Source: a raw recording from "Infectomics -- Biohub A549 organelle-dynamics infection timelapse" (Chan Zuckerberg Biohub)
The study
Live human lung adenocarcinoma cells (A549) carrying a fluorescent organelle reporter are imaged in 3D over time on Mantis, a combined label-free and light-sheet microscope, either uninfected or infected with Zika or dengue virus.

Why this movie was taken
It is one of 12 dengue fields (MOI 5) filmed with this marker, alongside 12 uninfected fields, in a collection made to follow organelles during infection; nobody chose it for what it shows. Top panel: fluorescence, green = TOMM20 (mitochondria), magenta = mCherry viral infection sensor. From general knowledge, not the record, such sensors are anchored in the endoplasmic reticulum and enter the nucleus once cut by the viral protease. Bottom panel: label-free phase of the same field, one plane. 32 frames, 24.9 min apart, from 5 h to 17.88 h after infection (taking the archive's time as that of the first frame); 0.168 µm per pixel. Fluorescence is a projection that may not span the whole cell depth, shown with gamma 0.7; bright parts can saturate. No bleaching, drift or focus correction; one empty end frame was cut.

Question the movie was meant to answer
Do the mitochondria, the sensor's brightness and location, and cell shape change over these hours, in which cells, and when?

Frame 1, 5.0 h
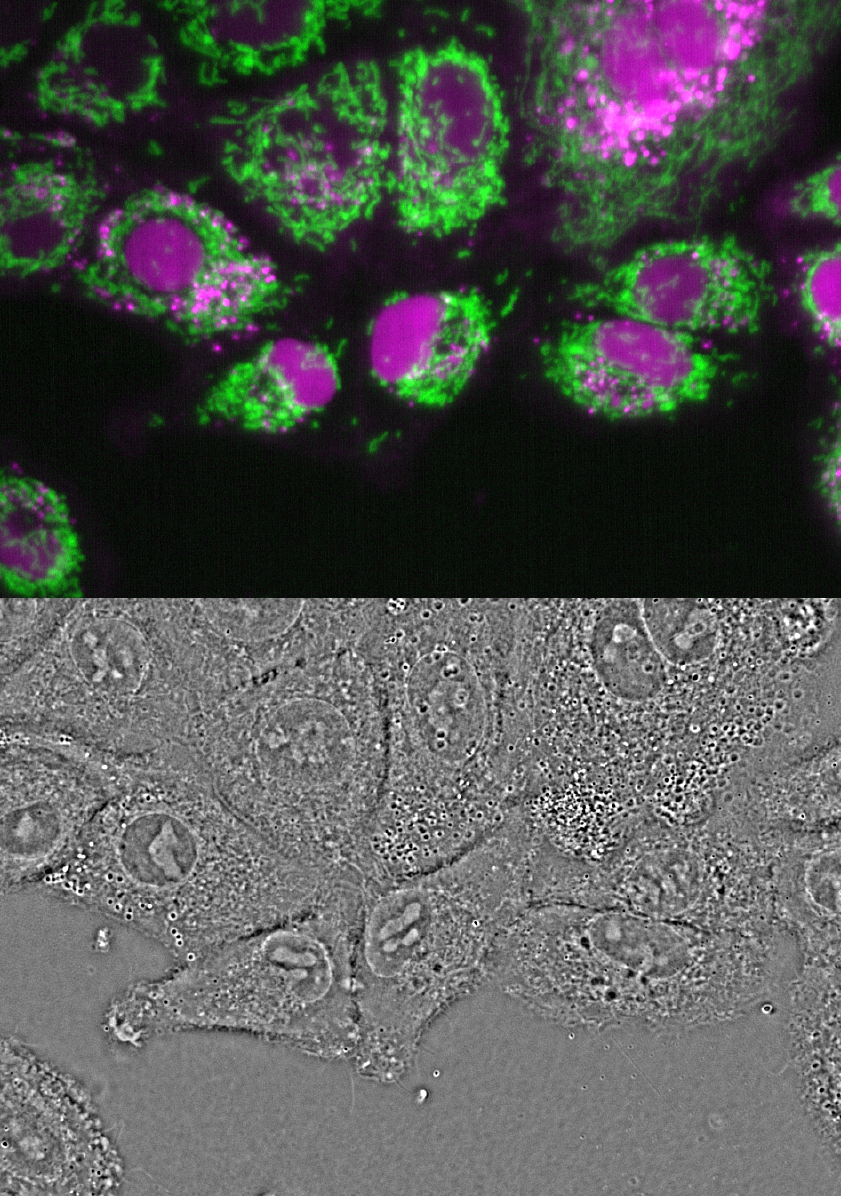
These A549 lung epithelial cells form the edge of a loose sheet beside bare substrate, and their mitochondria are marked by TOMM20, a receptor of the outer-membrane protein import machinery. Mitochondria normally fuse, divide and travel along microtubules. Dengue virus translates its polyprotein and copies its RNA on ER membranes, which contact mitochondria, and in other work its NS2B3 protease cuts mitofusins and impairs fusion [PMC4696832]. The movie asks whether the network, sensor and cell shape change as infection proceeds.

At 5 h the cells look healthy: they lie flat and joined, with intact nuclear outlines and distinct nucleoli in phase. Most pack short, tangled mitochondria around the nucleus, with a few isolated ones toward the periphery. A very large cell, apparently binucleate, instead spreads a dimmer, finer, thread-like network and is crowded with granules, possibly lipid droplets or lysosomes.

The sensor already fills several nuclei, typically at about twice the level of their surroundings, while others keep it as a dim cytoplasmic haze. In uninfected fields filmed alongside, nuclei are usually darker than the cytoplasm around them, so the bright nuclei here probably report protease that is already cutting. That is early: a similar ER-anchored reporter began entering nuclei about 8 h after infection [PMC9640912], so the start time or leaky cleavage deserves some doubt. Cytoplasmic sensor puncta also occur in uninfected cells and are no sign of infection; mCherry persisting in lysosomes would explain them.

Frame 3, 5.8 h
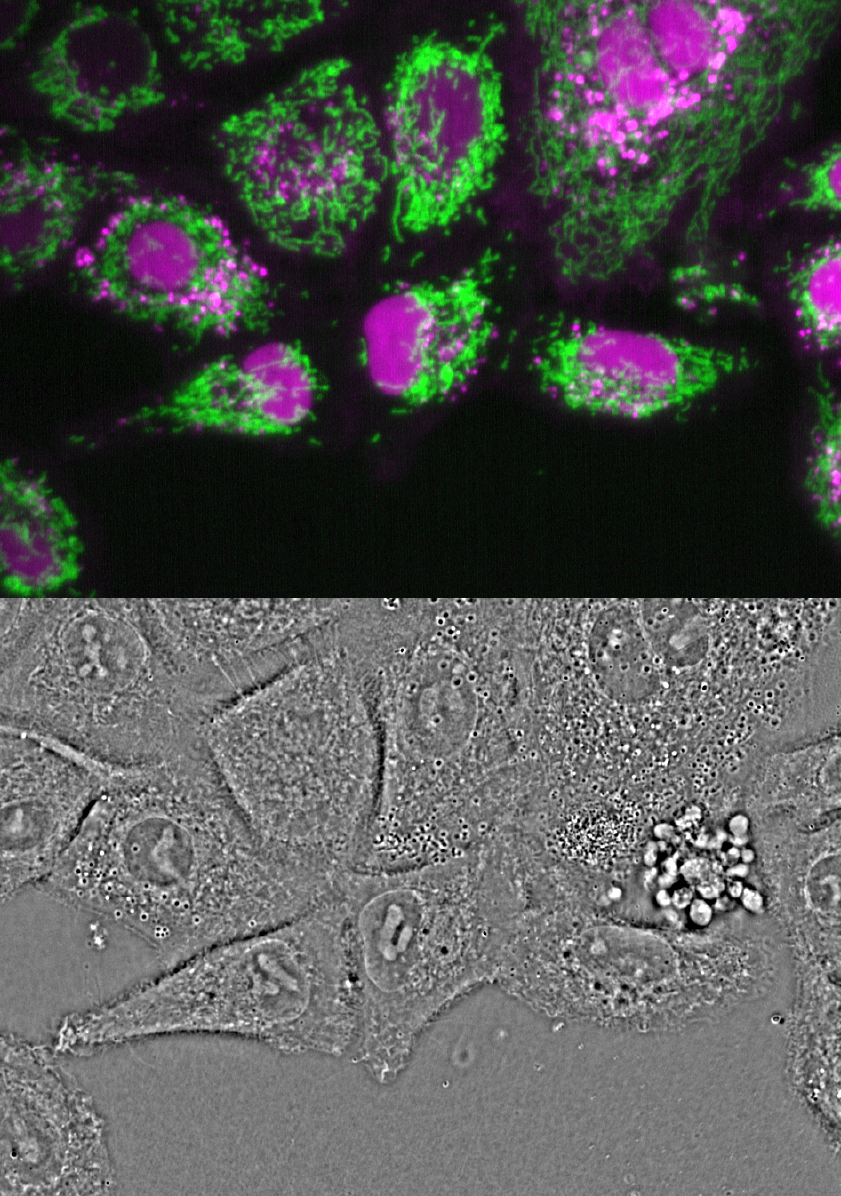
One epithelial cell next to the sheet's edge appears to die by apoptosis. At 5.4 h it was still flat, with nucleoli and a dense mitochondrial network; by 5.8 h it is a compact cluster of rounded blebs. Such collapse usually follows caspase activation of ROCK1, which drives actomyosin contraction and blebbing. Its nuclear sensor signal and most of its TOMM20 are gone, though the rounded body may simply sit outside the projected depth. Its nucleus held more sensor than uninfected nuclei do, so the cell was probably infected, but dengue rarely kills this early and the movie cannot say what killed it. Its immediate neighbour remains spread.

Higher in the sheet, another cell has pulled into a sharp-sided polygon, leaving thin retraction fibres. Its nuclear outline and nucleoli have disappeared and mitochondria spread across its centre, so it is probably entering mitosis, although thickening could hide the nucleus from the single phase plane. At the field's top edge, a further cell's nuclear sensor has spread through its cytoplasm, as nuclear envelope breakdown would do.

One edge cell has lengthened along the bare substrate, mitochondria extending into its process. The binucleate cell's two nuclei hold modestly more sensor than at 5.0 h, too early to call a trend.

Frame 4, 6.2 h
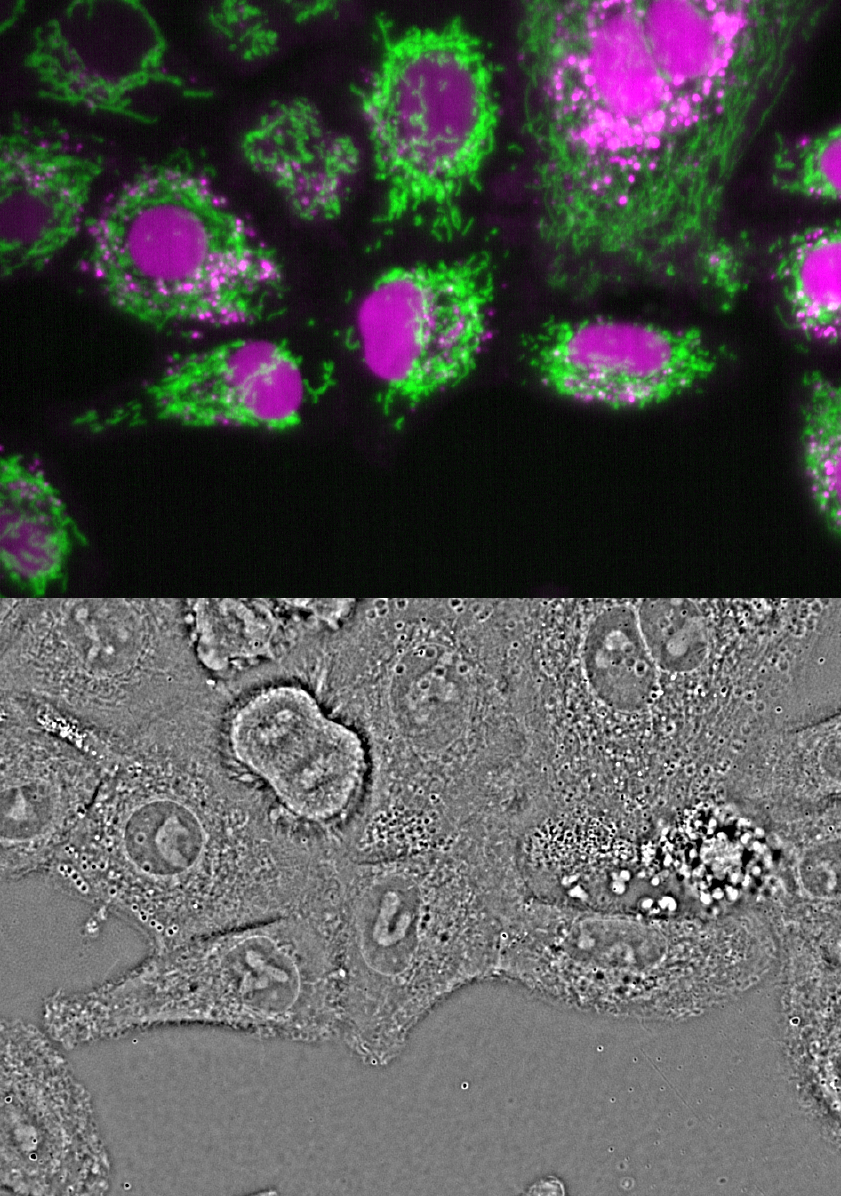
The polygonal cell was indeed in mitosis and is now beginning cytokinesis. It has rounded up and pinched into a peanut shape, with two parallel chromosome masses on either side of the waist. Anaphase has therefore pulled the chromatids apart, and an actomyosin ring is probably closing the furrow. Retraction fibres still tie the cell to the substrate. TOMM20-marked mitochondria and sensor puncta lie in both halves, so each daughter should inherit some of both, while mitochondria leave gaps where the chromosomes probably sit. The cell is progressing through division at 6.2 h, whether or not it is infected.

A second cell, at the top of the field, has also rounded up and its mitochondria have drawn together. Its nuclear sensor had already dispersed at 5.8 h, which makes mitosis likely, but it is cut off by the field edge and could be dying.

The apoptotic cell has broken into smaller bodies scattered along the gap between its neighbours, which remain spread. Both nuclei of the binucleate cell are clearly brighter in the sensor channel than at 5.0 h, the lower one by about half and now close to saturation. Free mCherry released by viral protease would accumulate like this, but the gain must persist to count.

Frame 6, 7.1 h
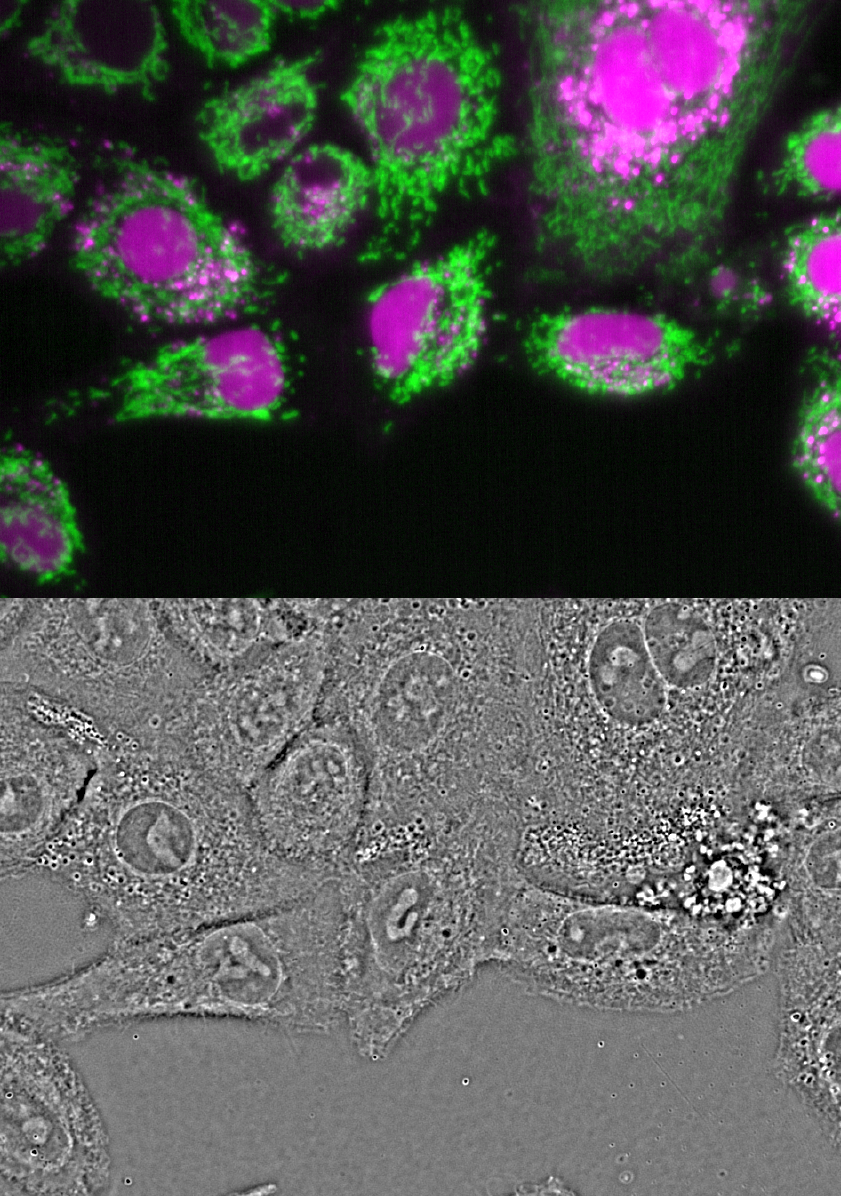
The dividing cell has completed cytokinesis and its daughters are returning to interphase. By 6.7 h they were two separate, still thick cells pressed together; by 7.1 h they have flattened, retraction fibres are gone, and nucleoli are reappearing. Falling CDK1 activity normally permits this respreading and nuclear reassembly. TOMM20-marked mitochondria now ring a cleared nuclear space in each daughter. Both nuclei remain sensor-poor; the sensor stays in the cytoplasm and along a nuclear rim, where uncut ER-anchored reporter would sit, so there is no sign of strong cleavage here yet.

The rounded cell at the top has also divided: two small nuclei, both carrying sensor, stand in its place from 6.7 h as it respreads. Its nuclear sensor was lost at 5.8 h and is back by now, as expected if free mCherry escapes at envelope breakdown and re-enters rebuilt nuclei. The edge cell has pushed its process across the bare gap to the neighbouring cell's border, with few mitochondria near its tip.

One rounded apoptotic fragment now shows sensor signal, supporting the idea that some of the dead cell's label was simply outside the projection. The binucleate cell's nuclei dim at 6.7 h, when the whole field dims, then brighten beyond their earlier level until the lower one saturates. The gain since 5.0 h has therefore persisted, and continuing cleavage is its likeliest source.

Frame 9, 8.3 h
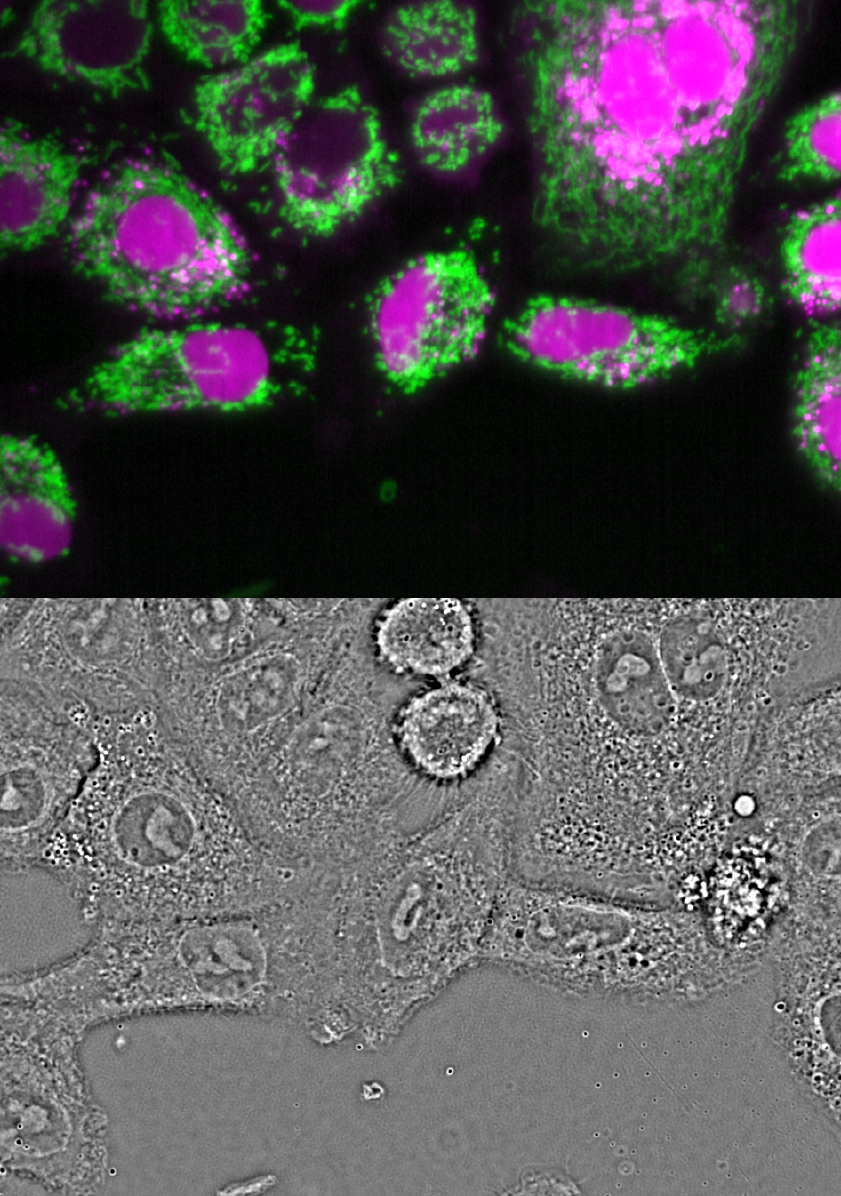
Another cell, beside the binucleate one, enters mitosis and divides, so infection pressure has not halted the cell cycle in this part of the sheet. It is still flat with nucleoli at 7.5 h, has retracted and lost its nuclear outline by 7.9 h, and by 8.3 h is two rounded, fringed daughters still in contact, with cytokinesis complete or nearly so. Its nucleus had held more sensor than uninfected nuclei do, so this is probably an infected cell dividing.

That nuclear sensor signal disappears at 7.9 h and spreads evenly through the cell as short mitochondria cross its centre. Nuclear envelope breakdown probably releases free mCherry into the cytoplasm; mitotic CDK1 normally activates Drp1 to fragment mitochondria. Faint sensor signal in the daughters cannot yet show whether it has been reimported.

The earlier daughters continue spreading, one with a clearly enlarged nuclear space, yet their nuclei remain sensor-poor. The apoptotic debris has been gathered into a compact cluster, perhaps by neighbours pushing or beginning to engulf it.

Both nuclei of the binucleate cell have now filled with sensor to saturation, from well below it at 5.0 h, and a neighbour cut off by the field edge has brightened strongly too. No uninfected field shows nuclei filling like this, so viral cleavage is the best explanation, and these cells run ahead of the rest of the sheet.

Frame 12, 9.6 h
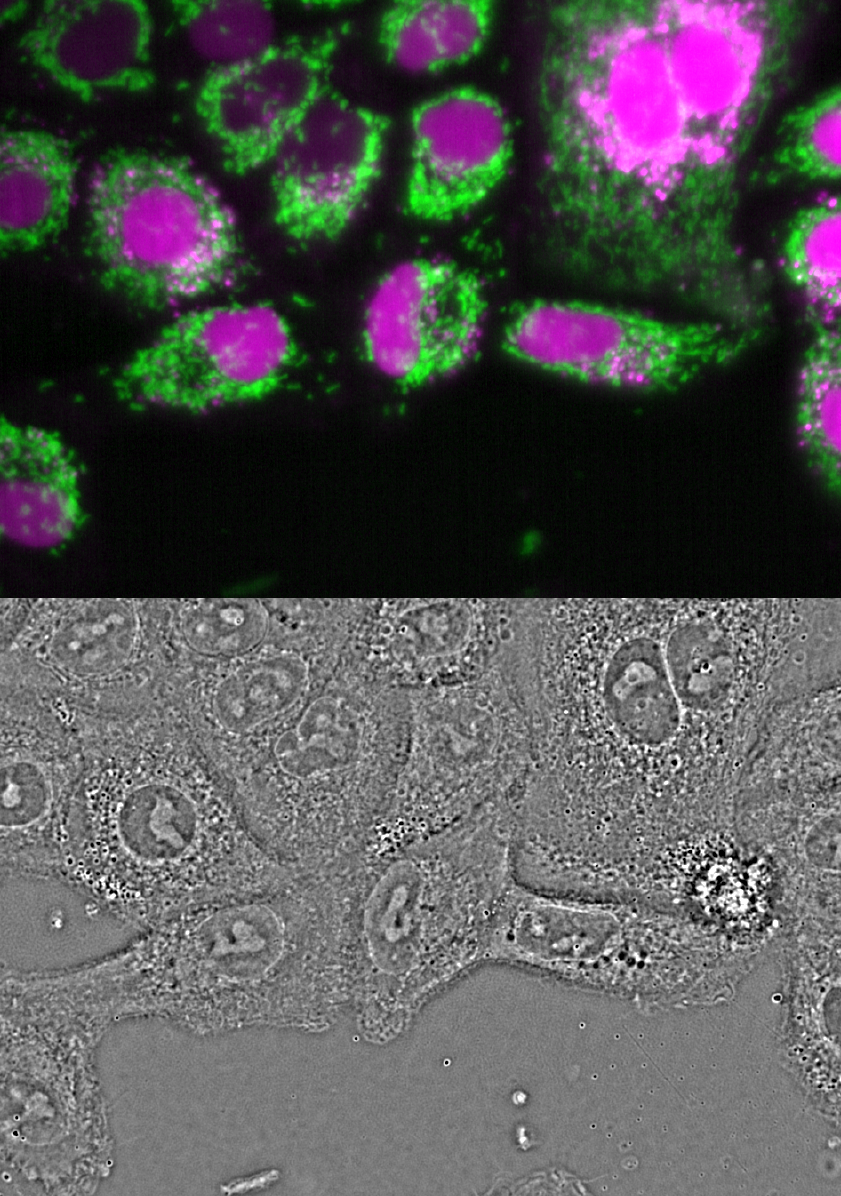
The latest pair of daughter cells has rebuilt nuclei that take the sensor back up, completing the loss and recovery expected if free mCherry escapes at nuclear envelope breakdown and then redistributes. By 8.7 h both daughters have nuclear signal, and the lower one is already flat and joined to its neighbours, with its TOMM20-marked mitochondria packed on one side of the nucleus. The upper daughter lags, remaining thicker and granular in phase at 9.6 h. Uninfected daughters filmed elsewhere rebuild dark nuclei, so the returning sensor had already been cut. Much of it is inherited, but the lower nucleus alone now holds about as much projected signal as the mother's did, so new cleavage may add to it unless thickness explains the gain.

The first division's daughters, from a different mother, still have the faintest nuclei of the dividing cells, and the lower one has developed an indentation.

In one granular cell near the sheet's edge, mitochondria, sensor puncta and phase granules draw closer around the nucleus while the cell stays spread. Retrograde transport along microtubules could do this, but an infection effect is unproven.

The binucleate cell's threads blur by 9.6 h, alongside softer detail elsewhere, so fragmentation cannot be claimed; its nuclei stay saturated with sensor. The apoptotic debris stays compact and loses most of its visible sensor signal, perhaps by leaving the projected depth.

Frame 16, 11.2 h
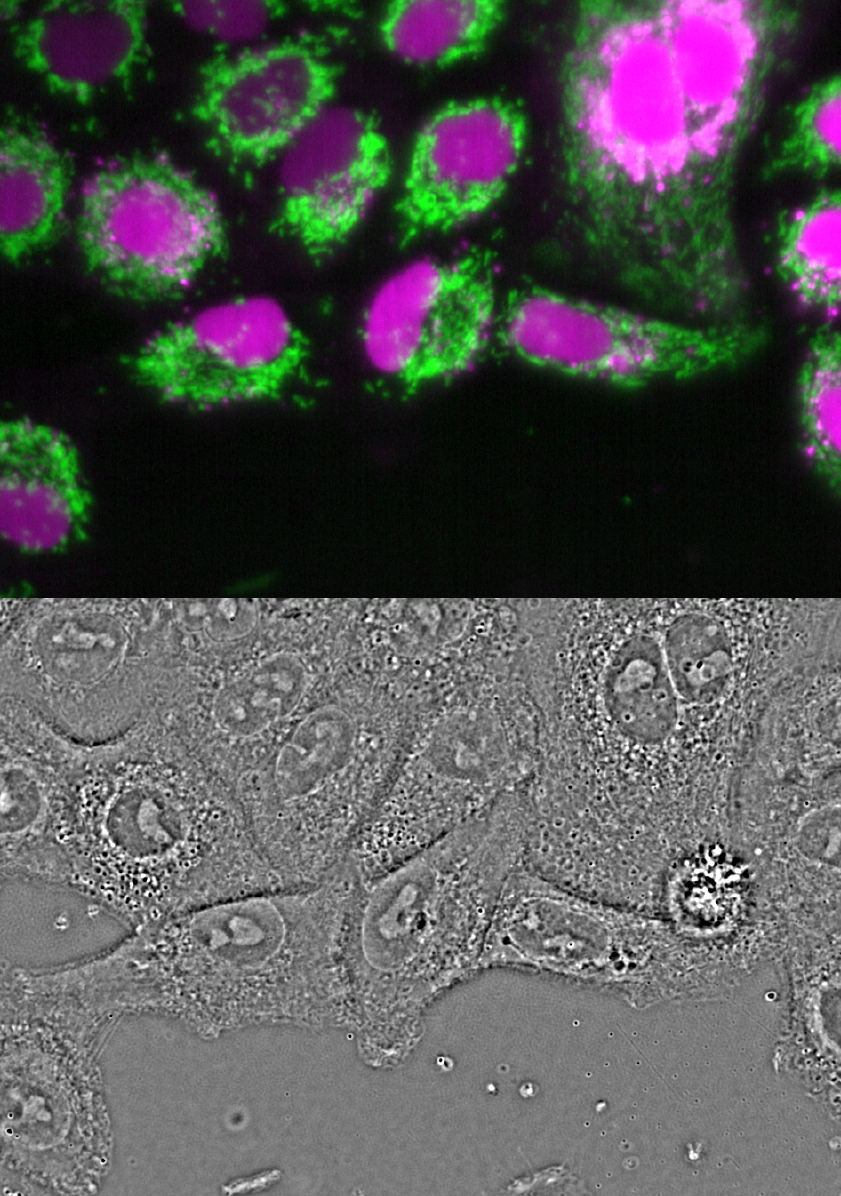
Free sensor is now building up in nuclei that had been poor in it, while the sheet itself is quiet: no cell divides or dies. The first division's lower daughter and a cell higher in the sheet each gain about one-and-a-half to two times their 9.6 h nuclear signal, and the other first daughter gains less. Steady gain in separate cells fits continuing viral cleavage, since nuclei in uninfected fields do not fill; these cells were probably infected later or more lightly, or express less sensor.

The slower daughter of the latest division has flattened and its nucleus is clear in phase, so its delayed respreading looks temporary rather than a sign of damage.

In an edge cell, mitochondria withdraw from a tapered extension into a crescent beside the nucleus, probably by microtubule transport as the cell repolarises. The middle edge cell pushes a blunt protrusion onto bare substrate, while its mitochondria stay behind on the sheet side of its nucleus.

The granular cell's phase granules and mitochondria form a tighter ring around a nucleus that looks smaller. Thickening or early stress could explain this.

The binucleate cell's threads sharpen in some frames and soften in others, so their earlier blur was probably focus, not fragmentation.

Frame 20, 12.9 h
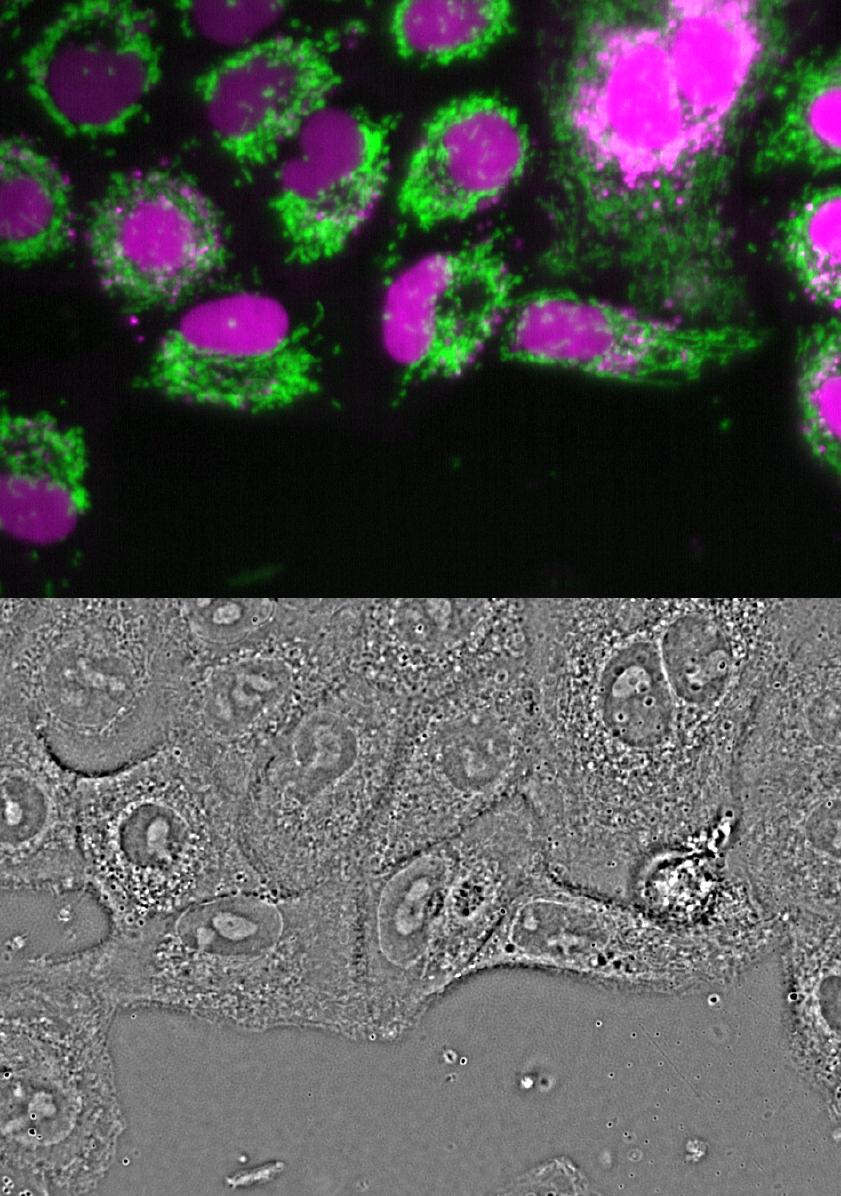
The sensor keeps accumulating in the initially poor nuclei: by 12.9 h the first division's lower daughter and the cell higher in the sheet hold about twice their 9.6 h nuclear signal or more, and little cytoplasmic haze is left in the higher cell. Loss from the ER pool with gain in the nucleus is what protease cutting predicts.

The middle edge cell gathers granules into a tight cluster beside its nucleus, and its other organelles make room for it. A gap is clear in the TOMM20-marked network by 11.6 h and persists at varying size. Phase shows granules massed there at 12.5 h, and by 12.9 h they form an oval patch in the hollow of a nucleus that was already curved. Lysosomes or lipid droplets drawn toward the centrosome by dynein would fit, as would a large vacuole or swallowed debris. Sensor puncta ring the patch but leave its middle empty, so it cannot be tied to viral replication. The same cell withdraws its blunt protrusion, so that advance was temporary.

Its left-hand edge neighbour keeps its mitochondria between the nucleus and the bare substrate, a polarised layout, and briefly sends a few elongated ones outward.

The granular cell stays spread, but its nucleus has shrunk to roughly three-quarters of its 9.6 h area, so compaction or mild stress remains possible. The debris changes shape, perhaps pushed by neighbours.

